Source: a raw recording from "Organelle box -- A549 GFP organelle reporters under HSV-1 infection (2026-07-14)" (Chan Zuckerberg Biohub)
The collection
Live A549 human lung adenocarcinoma cells, each well carrying one GFP-tagged organelle marker, were left uninfected or infected with mCherry-tagged herpes simplex virus 1 (HSV-1) at MOI 3 and filmed on a spinning-disk confocal. For this marker there are 32 infected fields (wells C5, D5) and 18 uninfected fields (wells A5, B5); fields of one well may overlap.

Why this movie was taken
It is one infected field among many, not chosen for what it shows. Top left: GFP-tagged PNPLA2, a marker for lipid droplets, as a maximum projection that may not span the whole cell depth. Top right: label-free phase, one plane. Bottom left: the virus's mCherry, which fills infected cells, one plane. Bottom right: Hoechst (DNA), one plane. Six frames, at 0, 3, 6, 9, 12 and 15 h after virus was added; cells can move, divide or detach unseen between frames. 0.351 µm per pixel. Fluorescence is shown with gamma 0.7 and fixed contrast, and the brightest parts can saturate; bleaching, drift and focus are not corrected.

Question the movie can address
Do the PNPLA2 signal, cell shape, nuclei and viral mCherry signal change over 15 h after virus is added, and if so when and in which cells?

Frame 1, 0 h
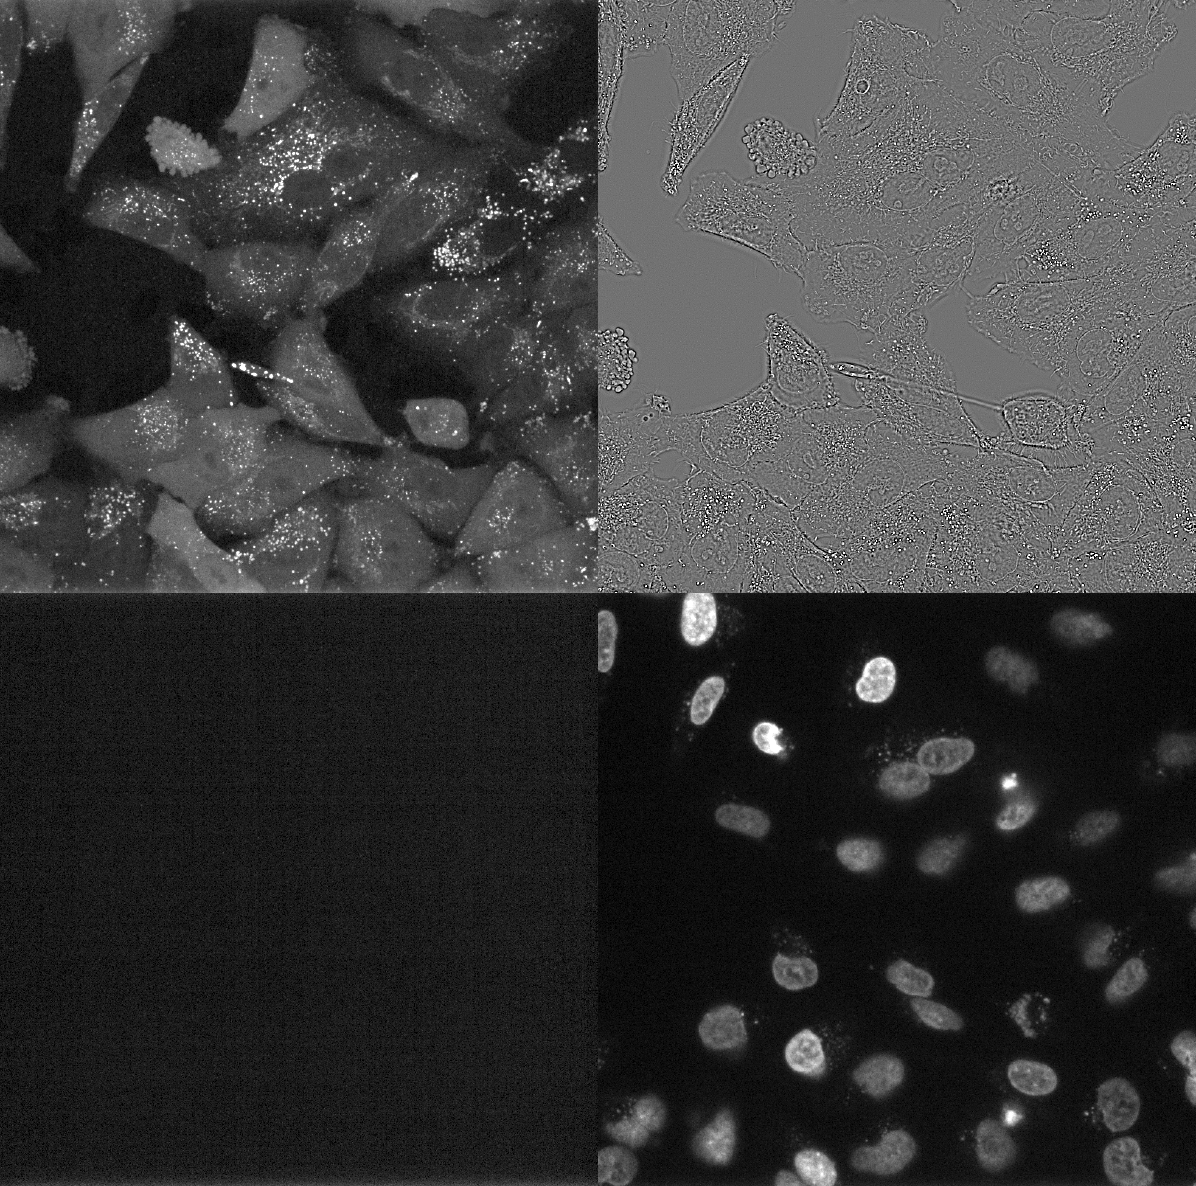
These are A549 lung carcinoma cells, an epithelial line that stores neutral lipid in droplets. PNPLA2, also called ATGL, is the lipase that makes the first cut in stored triglyceride. From other work, it moves between cytosol or ER and the droplet surface, where ABHD5 activates it and G0S2 restrains it, releasing fatty acids for oxidation, membranes and signalling. The GFP puncta therefore report lipase-decorated droplets, not lipid content or lipolysis itself. HSV-1 must enter, deliver its genome to the nucleus and express genes before mCherry can accumulate, so the experiment asks whether droplets, cell shape and chromatin change as that programme runs.

At 0 h no cell has detectable mCherry, as expected before viral expression; this does not show which cells have taken up virus. Most cells are flat and spread, with oval, textured interphase nuclei. PNPLA2 forms puncta, often clustered beside nuclei, over a diffuse pool, and cells differ widely: some are packed with bright droplets, others are mostly diffuse. This variation predates any viral effect. Two cells are already rounded and blebbing, one with a compact, bright nucleus. That is too early for viral replication; blebbing can be reversible, so stress is as likely as death. Another compact, raised cell keeps a long process across its neighbours and has ragged, clumped DNA.

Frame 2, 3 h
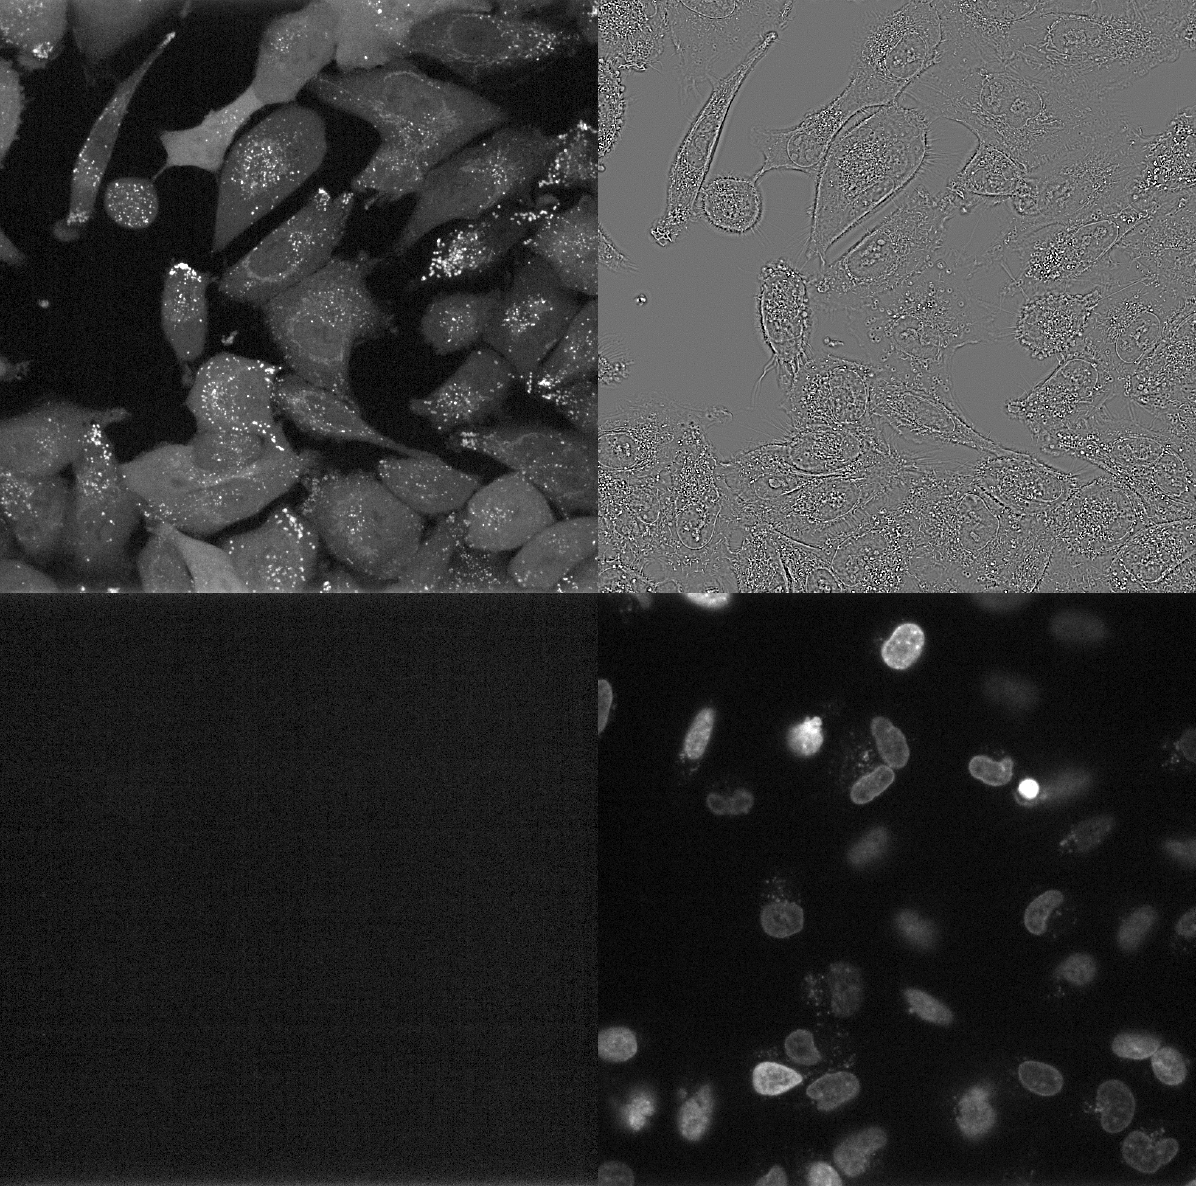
Many cells have begun to pull in from their neighbours, opening cell-free gaps: the area they cover falls by about a seventh, whereas in uninfected fields it holds steady or grows over the same 3 h. The broad binucleate cell, for example, is now a compact teardrop with its lipase-decorated droplets crowded around the nuclei, and a spread neighbour has rounded up around a bilobed nucleus. This suggests greater contractility or weaker adhesion. Exposure to virus is now the likelier cause than imaging stress, although differences in handling between wells are not excluded. No mCherry is obvious; only the rounded bilobed cell carries a trace just above background, so reporter lags the change in shape in nearly all cells.

Several nuclei are now indented, with Hoechst stronger at the rim than inside, a small average shift that uninfected nuclei do not show. That could be early chromatin rearrangement, but contraction and focus could contribute. PNPLA2 puncta persist, sometimes gathered at cell edges or tips, with no clear sign of overall droplet loss. In some flat cells the lipase also marks nuclear rims and fine strands, without any reporter. The blebbing cell with the bright nucleus appears, by position and its mostly diffuse PNPLA2, to have re-spread into an angular cell, so its blebbing was reversible.

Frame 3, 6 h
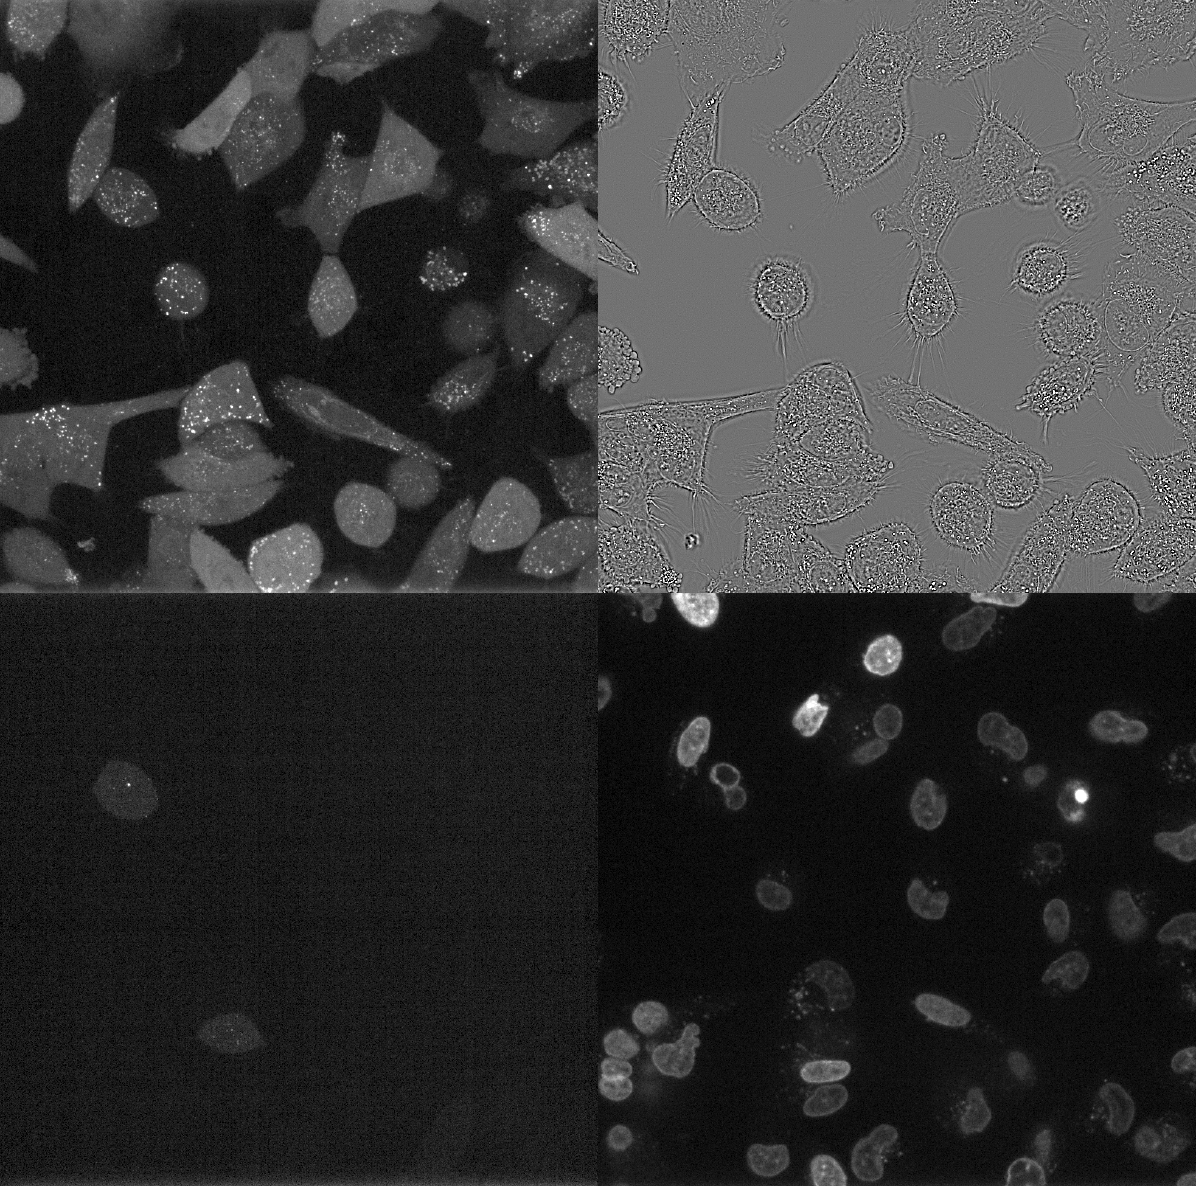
Viral gene expression has now become plain: the virus's mCherry faintly fills two cells, the one that had already rounded around a bilobed nucleus at 3 h and a small cell wedged within the lower cluster, and is weaker but detectable in a spindle-shaped cell near by. In the first, Hoechst now outlines two hollow lobes. In other cell types, growing HSV-1 replication compartments push host chromatin to the nuclear edge (PMC6832731), so this cell probably has an advanced nuclear infection. It had rounded when its reporter was only a trace, which supports infection as a cause of early retraction.

This interval brings the largest withdrawal so far, with about a quarter of the remaining covered area lost. Many mCherry-negative cells are spherical or spindle-shaped and trail thin retraction fibres, showing that they withdrew while some attachments held. Since uninfected fields do not retract, many of these cells are probably infected but below detection.

Lipase-decorated puncta persist in both brighter mCherry-positive cells. Elsewhere, several edge and tip clusters have dispersed; the elongated cell with a droplet-packed tip is probably now the isolated sphere with scattered puncta. Bright puncta have weakened across the field, but they do so in uninfected fields too, so this cannot be assigned to virus. Stronger diffuse PNPLA2 in rounded cells may simply reflect thickness.

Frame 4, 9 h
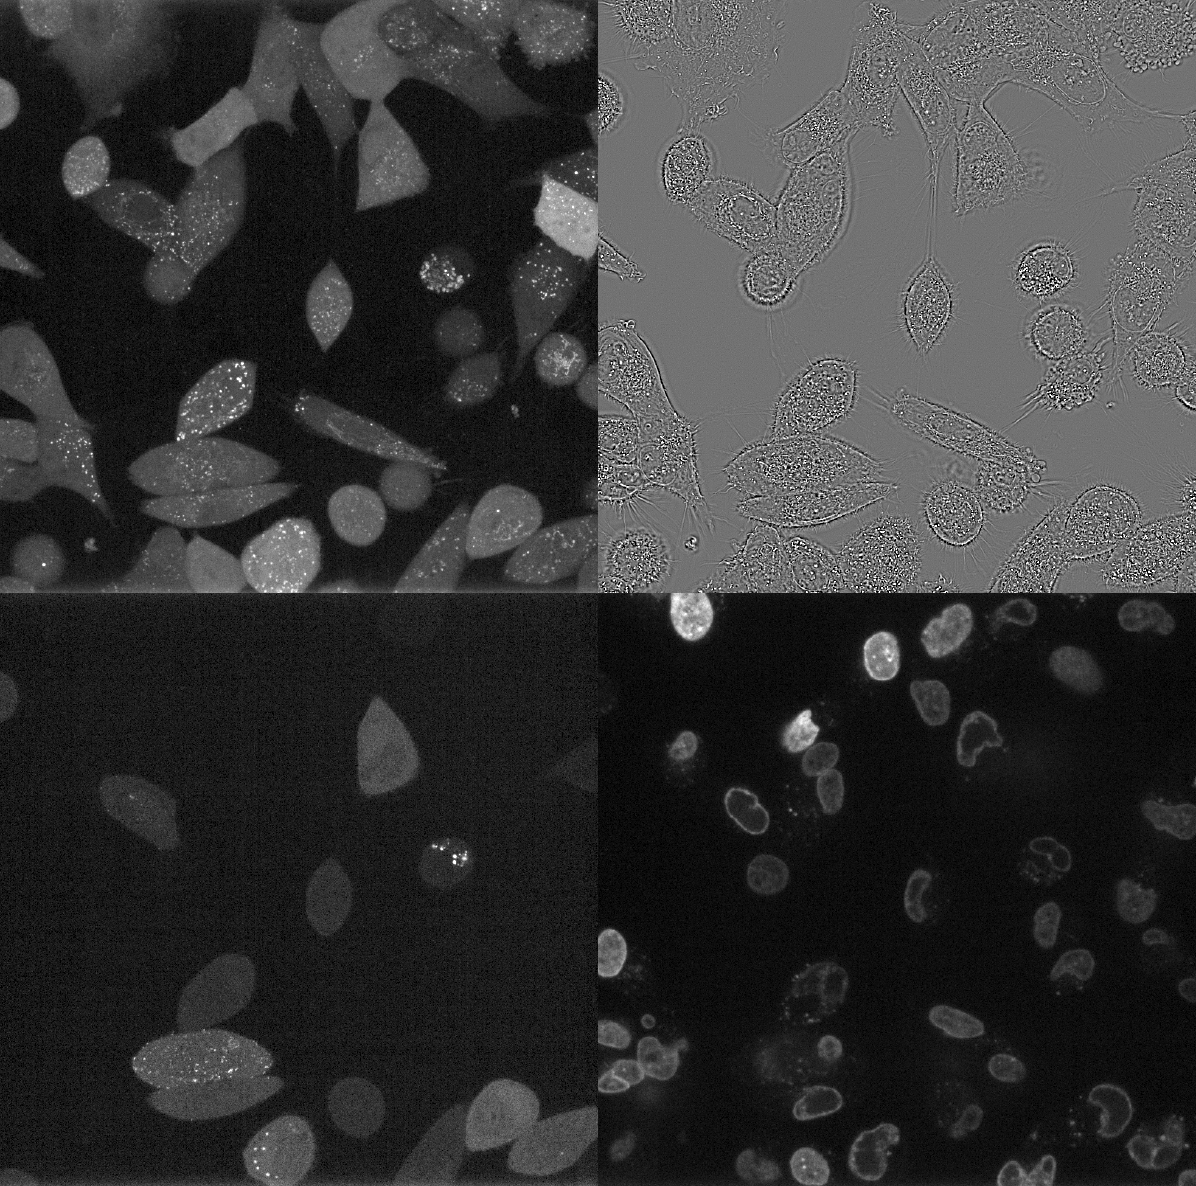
Viral gene expression has now spread from three cells to about fifteen, so this interval covers a broad onset of detectable reporter. The variation in onset and brightness probably reflects different infection starts or speeds. The triangular cell's nucleus has hollowed into a rim of Hoechst as mCherry appeared. The sphere packed with lipase-decorated puncta also has a hollow, bilobed nucleus, and both fit growing replication compartments displacing chromatin. Nearly all measurable mCherry-positive nuclei are strongly rimmed, while no measured mCherry-negative nucleus is. The sphere's bright mCherry granules appeared with its reporter and lie mostly apart from the puncta; they are probably viral or reporter assemblies rather than pre-existing autofluorescence.

The flat cell has withdrawn its long process from its neighbour, which has become an mCherry-positive oval. The first mCherry-positive cell has instead elongated, while brightening little, so expression does not enforce rounding; several spheres remain mCherry-negative.

PNPLA2 shows no uniform response. Puncta persist in many mCherry-positive cells. Curved, thread-like signal is now clear in one strongly mCherry-positive cell, but also in a sphere and an elongated cell with no detectable mCherry, so threads do not need visible reporter. They may be clustered droplets or lipase-bearing membranes. The isolated mCherry-negative sphere appears to have lost most large puncta, though depth or identity could mislead.

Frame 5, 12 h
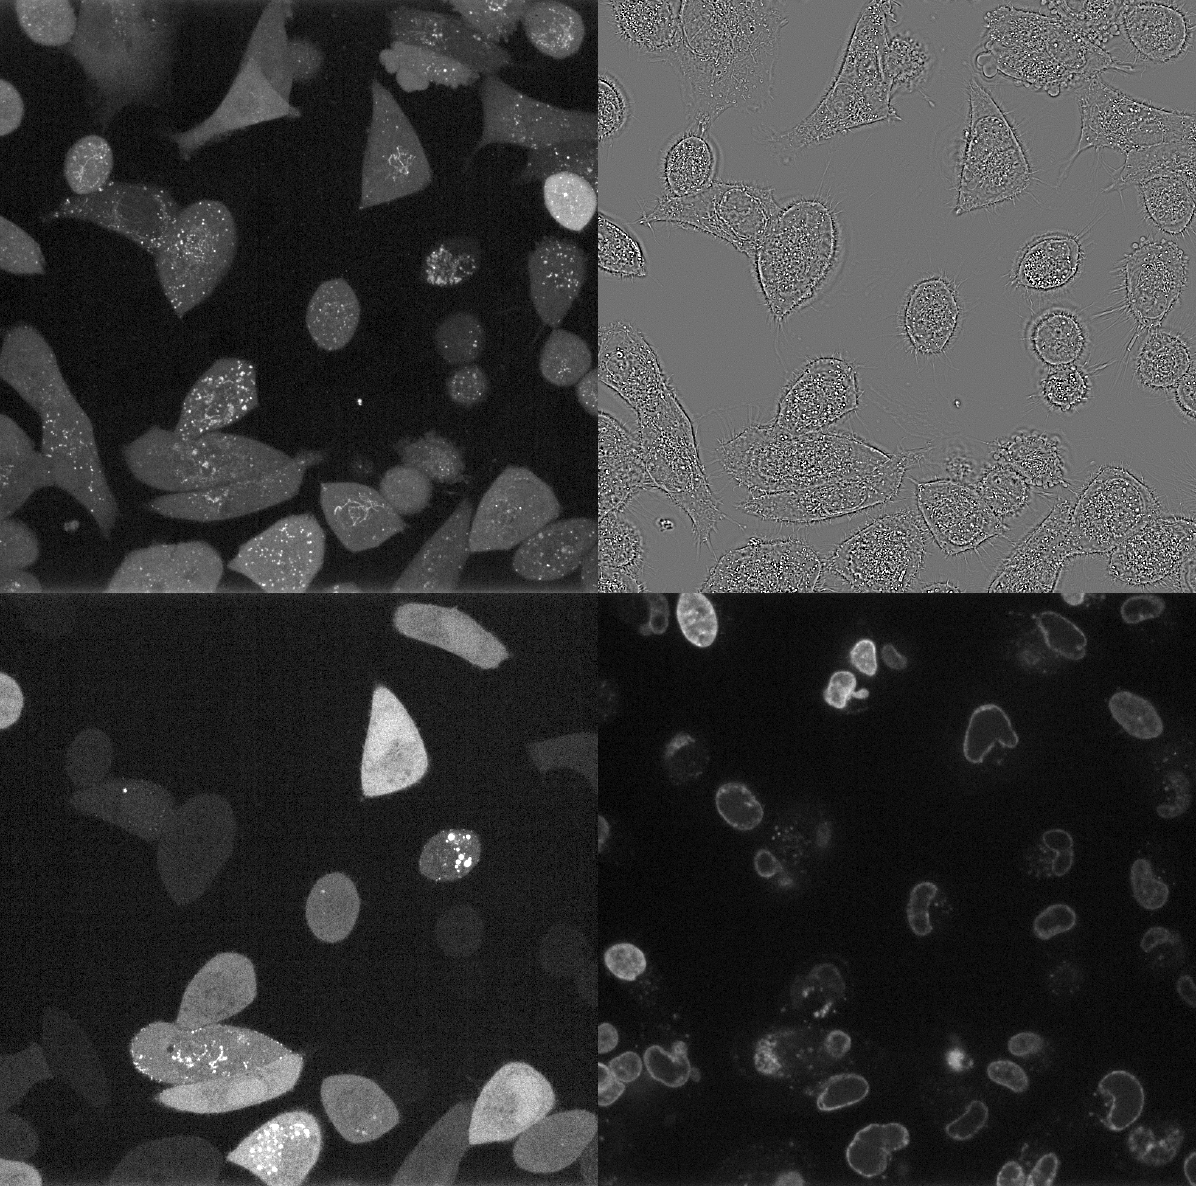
Viral gene expression is now climbing steeply in many cells that switched on by 9 h: the triangular cell's mCherry is nearly four times brighter, while others, including most of the left-hand cluster, are only now faintly positive. The exception is the first cell to switch on, which has stayed dim, so early onset does not guarantee strong expression. The triangular cell's nucleus has enlarged by about 30%, from roughly 220 to 290 µm² in section, with a notched, hollow Hoechst rim, as expected if replication compartments keep expanding.

PNPLA2 forms curved threads beside the nucleus in cells at very different stages: the strongly expressing triangular cell, the moderately bright sphere that has re-spread, and an oval that is barely mCherry-positive. In the triangular cell they sit at the nuclear notch, in a zone with less mCherry. That suggests lipase on a membrane network, perhaps ER or Golgi, or droplets strung together, possibly along microtubules; this marker alone cannot decide. Puncta persist elsewhere, and one puncta-poor sphere now has several large ones, so few puncta in one frame is not reliable evidence of droplet consumption.

Bright mCherry granules have enlarged or multiplied in three cells. The elongated mCherry-negative cell has probably collapsed into a ragged, blebbing one; beside it a small body with condensed DNA has appeared, so some cell has probably died here. The flat cell with a textured nucleus remains mCherry-negative and spread.

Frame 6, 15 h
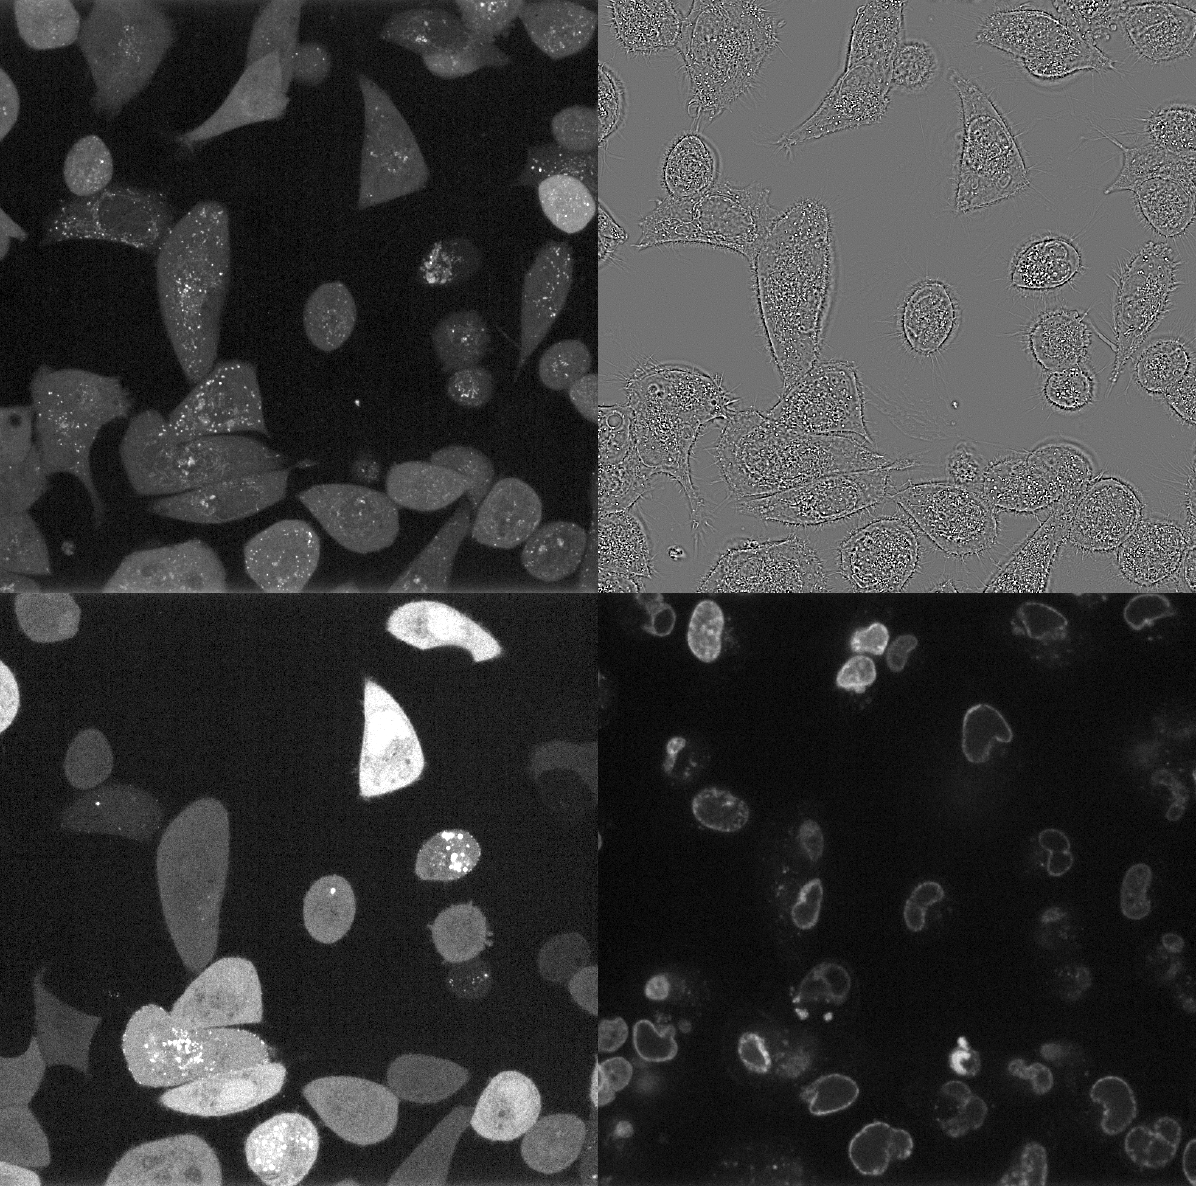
Viral gene expression keeps rising and recruiting cells: the triangular cell and the curved one above it are near saturation, the tall oval has brightened about fourfold, and several previously dark or barely positive cells now express mCherry. The first cell to switch on is still dim. In the two brightest cells, mCherry is strongest over the hollow Hoechst-rimmed nucleus, suggesting nuclear accumulation, though thickness could contribute. The flat cell with the textured nucleus and the bright-nucleus pair remain mCherry-negative and keep filled nuclei, as uninfected cells do, which links hollowing to infection. The flat cell has nevertheless drawn in, so shape again changes without visible reporter.

The curved PNPLA2 threads have largely gone from the triangular cell, the re-spread cell and the faint oval, leaving diffuse signal and puncta; faint strands remain in the granule-rich cell. The lipase arrangement was therefore temporary in those three cells; its membrane or droplet origin remains unresolved.

Shape is still reversible. The tall oval has extended to touch the lower cluster, and several ragged cells have smoothed, so their blebbing was not terminal. The small mCherry-negative body with condensed DNA, present since 12 h, is now clearly fragmented and probably dying or dead; most infected cells remain attached.

